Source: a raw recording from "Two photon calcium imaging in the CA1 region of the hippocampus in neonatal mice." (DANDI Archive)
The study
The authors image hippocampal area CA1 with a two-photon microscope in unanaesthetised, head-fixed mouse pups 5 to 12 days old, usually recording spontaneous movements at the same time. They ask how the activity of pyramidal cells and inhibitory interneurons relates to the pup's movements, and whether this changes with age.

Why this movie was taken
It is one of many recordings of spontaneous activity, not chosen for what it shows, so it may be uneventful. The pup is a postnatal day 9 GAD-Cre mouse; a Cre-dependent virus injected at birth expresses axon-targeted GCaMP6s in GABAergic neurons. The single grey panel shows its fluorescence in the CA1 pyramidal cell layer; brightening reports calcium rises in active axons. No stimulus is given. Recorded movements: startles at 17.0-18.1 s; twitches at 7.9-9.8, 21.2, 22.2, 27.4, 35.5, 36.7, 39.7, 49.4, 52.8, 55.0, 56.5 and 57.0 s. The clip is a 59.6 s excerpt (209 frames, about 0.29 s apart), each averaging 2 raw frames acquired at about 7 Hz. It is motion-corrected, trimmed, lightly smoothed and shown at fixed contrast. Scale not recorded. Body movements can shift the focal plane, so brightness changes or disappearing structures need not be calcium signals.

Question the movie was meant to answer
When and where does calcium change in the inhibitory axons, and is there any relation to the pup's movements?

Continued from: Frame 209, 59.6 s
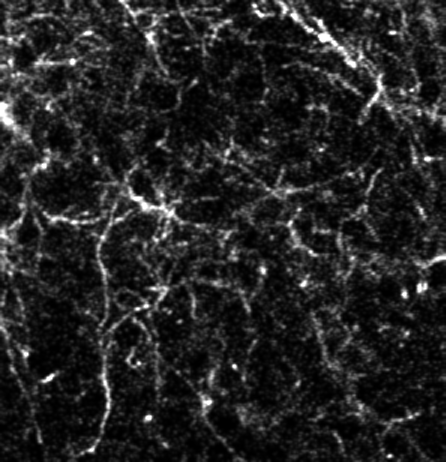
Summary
GABAergic interneurons run beaded axons around dark gaps, probably unlabelled pyramidal cell bodies, where release from varicosities could restrain firing. Spikes open axonal calcium channels, so GCaMP6s brightens along branches and then fades as calcium is cleared.

The axons began bright, dimmed about fivefold by 4 s and partly recovered by 5.2 s. Many rose together during the first twitch bout (8.9 s), after the startle (17.5 s) and within about a second of later twitches (21.5–21.8, 28.1, 37.5, 53.6–54.7 s). Others rose without a preceding recorded movement: a small rise at 7.4 s, the mesh at 25.8 s, a long axon at 32.7–33.2 s and many branches at 47.6 s. Some rises came shortly before twitches (34.4–35.0, 39.5, 56.2 s). The deepest lows came near 4.0, 13.5 and 31.2 s. From 56.7 s the axons stayed at their brightest since the start, and a long descending axon strengthened from 57.6 s.

Focus changed repeatedly, so many brightness changes probably mix calcium with tissue displacement.

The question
This movie answers the question only partly. Probable calcium rises involve the central branches, upper-edge axons and the mesh beside the soma-like structure. The more convincing ones are at 28.1, 34.4–35.0, 37.5 and 39.5 s, where the same branches brighten and their arrangement hardly changes. The rises at 5.2 and 32.7–33.2 s are less secure, because the ring and its patch brighten with the axons and the plane seems to have moved.

The relation to movement is partial. Rises begin at or within about a second after movements at 7.9, 17.0, 21.2, 27.4, 36.7 and 52.8 s. No new rise follows the 22.2, 35.5 and 55.0 s twitches, little is added at 49.4 s, and others begin before twitches or apart from them. On average the axons are somewhat brighter just after movements than just before, but about one in ten random placements of the same movements does as well, so this minute cannot establish a link. Displacement at some movements adds to the doubt.

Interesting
1. Several rises begin before a twitch (34.4–35.0, 39.5, 56.2 s). Internal or pre-movement drive could recruit the axons, but undetected movements, late responses to earlier twitches or chance could explain this. Confidence is low to moderate. Event-triggered averages against shuffled twitch times over the full recording, with finer movement recording, would test it.

2. The descending axon beside the central branches is lit almost continuously at 24.9, 33.0, 47.6 and 59.6 s, with different neighbours bright each time. Interneurons may join shared events in varying combinations. However, for a given overall brightness this axon tends to be strong when the soma-like structure is weak, which suits a shifting plane. Confidence in selective recruitment is low. Fast multi-plane imaging with a calcium-insensitive second fluorophore would separate the two.

3. The ring drops abruptly at two movements: between 8.0 and 8.3 s, before the axons brighten, and between 49.3 and 50.1 s, while the total axon signal hardly changes. It is probably a cell body with an unlabelled nucleus, or axon around a pyramidal cell, moving out of focus; a real calcium fall is less likely. Confidence in displacement is moderate. In awake mice, axial shifts of several micrometres can brighten or dim boutons and imitate activity (PMC7318612). A volume stack and post-hoc staining would identify the ring.

